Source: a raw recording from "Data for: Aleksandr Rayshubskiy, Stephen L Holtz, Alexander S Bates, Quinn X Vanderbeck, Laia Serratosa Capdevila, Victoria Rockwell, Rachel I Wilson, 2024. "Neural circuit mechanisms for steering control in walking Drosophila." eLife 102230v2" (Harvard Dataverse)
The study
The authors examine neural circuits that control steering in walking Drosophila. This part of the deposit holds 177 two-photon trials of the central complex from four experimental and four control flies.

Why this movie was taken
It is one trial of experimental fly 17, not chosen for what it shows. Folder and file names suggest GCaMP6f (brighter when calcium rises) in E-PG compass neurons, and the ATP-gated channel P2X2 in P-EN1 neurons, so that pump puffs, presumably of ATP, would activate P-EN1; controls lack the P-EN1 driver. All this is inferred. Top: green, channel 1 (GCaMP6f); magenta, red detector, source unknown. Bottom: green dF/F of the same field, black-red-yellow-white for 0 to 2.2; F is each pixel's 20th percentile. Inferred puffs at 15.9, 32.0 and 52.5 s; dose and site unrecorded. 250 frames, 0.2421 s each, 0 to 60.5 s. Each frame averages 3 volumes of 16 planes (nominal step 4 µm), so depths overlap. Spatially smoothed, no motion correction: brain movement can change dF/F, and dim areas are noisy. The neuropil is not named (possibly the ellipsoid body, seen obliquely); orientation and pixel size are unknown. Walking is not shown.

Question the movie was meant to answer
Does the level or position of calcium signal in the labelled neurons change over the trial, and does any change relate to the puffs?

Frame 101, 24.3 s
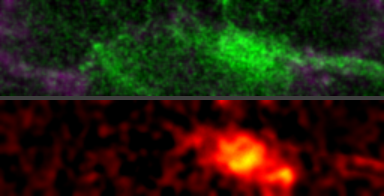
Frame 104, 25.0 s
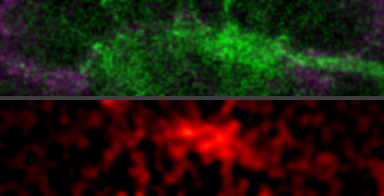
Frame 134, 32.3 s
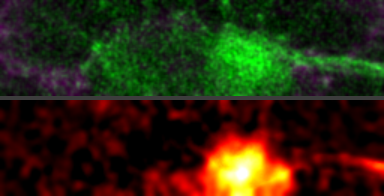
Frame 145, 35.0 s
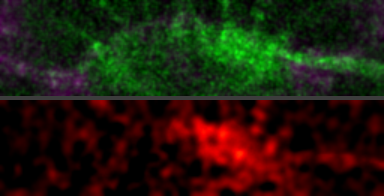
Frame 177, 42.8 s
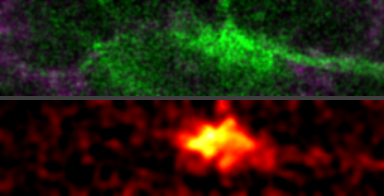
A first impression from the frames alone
A faint delayed echo appears in the puff-linked sector about 4 to 7 s after each puff, before the next bump ignites. Frames: after each post-puff bump fades, weak calcium reappears in the same deep flank (about 22.4 to 23.8 s, 36.2 to 38.1 s, and 57.8 to 58.6 s). Each echo is followed within about 2 s by a stronger bump in shallower cells (24.3, 38.6 and 60.0 s). The notes describe these separately but never link them. No clear echo precedes the first puff. Inference: the displaced sector may keep a low-level trace, from residual ATP, lingering P-EN1 excitability or subthreshold persistence, and this trace may bias where the next bump nucleates. Against this, a small deep focus also appears near 47.1 s, about 15 s after a puff, and three events could align by chance.

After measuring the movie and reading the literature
Compass signal dims near its pushed-to position
After a puff pushes the fly's internal compass signal to one side, it moves away, dims and then shows up faintly at the pushed-to side again; this followed all 4 usable puffs in two recordings of one fly but at most 2 of 9 in two others, so it is probably the ordinary signal wandering at low strength, although the cause was not tested.

What could not be tested comes first. Walking is not shown, so pauses and turns are inference. Depth motion is unmeasured, the no-puff movie was unreadable, and the lower ring is outside the field.

The fly's compass is one bump of activity in the E-PG ring. An ATP puff onto P-EN1 cells throws it to a new place, usually the same one, and it often returns. The first reader saw a faint echo at the displaced place later.

The faint signal is real after 3 of 3 puffs here. Raw green in the displaced sector is 0.23, 0.32 and 0.27 above baseline, against -0.01 in pre-puff quiet, with a map like the puff response (r 0.81-0.85). Of low-amplitude frames, none of 42 before puffs, 82% of 38 at 3-10 s, and none of 26 later lie in the deep sector. 'Delayed echo' is too strong: peaks come at 5.4-8.3 s, the signal never reached baseline after puff 2, and the next bump starts deep in 2 of 3 cases, the third at 49 degrees.

Angle tracking gives a simpler picture. The bump is thrown to about -9 degrees, moves out to 67, 32 and 49 degrees, dims, and is found near 0 again. I read this as one ordinary bump wandering at low strength. Bump amplitude is known to vary with turning (PMC5440168). The cause here is untested.

A drug residue should leave a signal after most puffs. Over four experimental movies it follows at most 6 of 13, all in fly 17: 3 of 3 here, 1 of 1 in fly17_31, at most 2 of 4 in fly17_05, and 0 of 5 in fly19_04, where the bump came back strongly rather than faintly. After puff 2 of fly17_05 the response was as large but the sector stayed empty. In fly17_31, 28% of low-amplitude frames before the puff were already deep. A control lacking the driver shows strong spontaneous bumps in a similar region.

Some results go against my reading. In this movie the dim bump was never deep before the first puff, so the puff did change where it sat. Shallow suppression does not separate the accounts. A bump leaving and re-entering the bottom edge could mimic fading and return; depth averaging may add to this. The p values are post hoc and uncorrected.

The nearest opened work is the source paper (PMC12279373). It analyses jump and return but discards trials with fading bumps. What is left as new is small: in two movies of one fly, a dim bump near the jump site. A lasting bias on the next sweep appears here (onsets 75-104 degrees before, 0-65 after) but not in fly17_31 or fly17_05.

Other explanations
(1) Residual ATP or lingering P-EN1 excitability. For: map matches the puff response (r 0.81-0.85); puff-like maps confined to 3-10 s after puffs in two fly-17 movies (55% of 40 frames and 5 of 6 frames). Against: no faint signal after at least 7 of 13 puffs in experimental flies, including puff 2 of fly17_05 with an equally large response (deep -0.01 to 0.03 from 4 to 9 s); signal falls then rises after puffs 1 and 3; pulses last 50-100 ms. No direct test was possible. About 12%.
(2) The fly's turns, goal-directed correction and overshoot, move the bump. For: compensatory turns are reported, bump returning in 40% of trials. Not testable without walking; could be the cause behind the best explanation. About 12% as a separate account.
(3) Chance alignment of spontaneous bouts. For: three events, delays of 5.4-8.3 s, spontaneous cycling in control fly01. Against: 0 of 42 pre-puff low-amplitude frames lie deep. About 8%.
(4) Motion, focus, field edge, projection or display. The displayed dF/F is clipped at 0 and uses the 20th percentile, but raw green shows the signal too. Averaging 3 volumes of 16 planes cannot by itself create a puff-shaped map, but it mixes depths, and the cut-off ring could make a moving bump look like fade and return. About 3% as the source of the signal; more as the source of the apparent reappearance.

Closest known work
Nearest opened: PMC12279373 (passages), same dataset: bump jump to a repeated place, then return. Left as new: only that, in two movies of one fly, the dim bump is found near the jump site again before or around the next activation. PMC5440168 (opened, passages): bump amplitude varies with angular velocity; model of one persistent bump with inhibition; no puff-and-sag found in those passages. PMC10881393 (opened, passages): steering by heading versus goal, dependent on whether the fly stood still; no echo found. PMC5529380 and PMC5306390 (search result only, not opened): persistent activity in ring models. Green et al. 2017 and 2019, likely the most relevant stimulation studies, were not obtained, so novelty against them is unchecked; a guessed id opened an unrelated paper.

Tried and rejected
No-puff fly19_11 rejected as stripes without anatomy. The time-since-puff windows and rotation statistics of a check used the wrong puff and are replaced by a check. A check failed on an array shape. Angle tracking in a check gave NaN from empty bins; a check repeats it with every sector filled (450 px or more). Its printout was cut during the control's events, so I quote only the control figures that were printed. Dropped after a check: that suppression of shallow cells points to one bump, and that the 47 s event starts as deep as the echoes (its onset is 47 degrees). Automatic onset calls sometimes merge neighbouring events (17_05, 19_04), so onset angles there are rough. Echo size against next bump position not tested: three events.

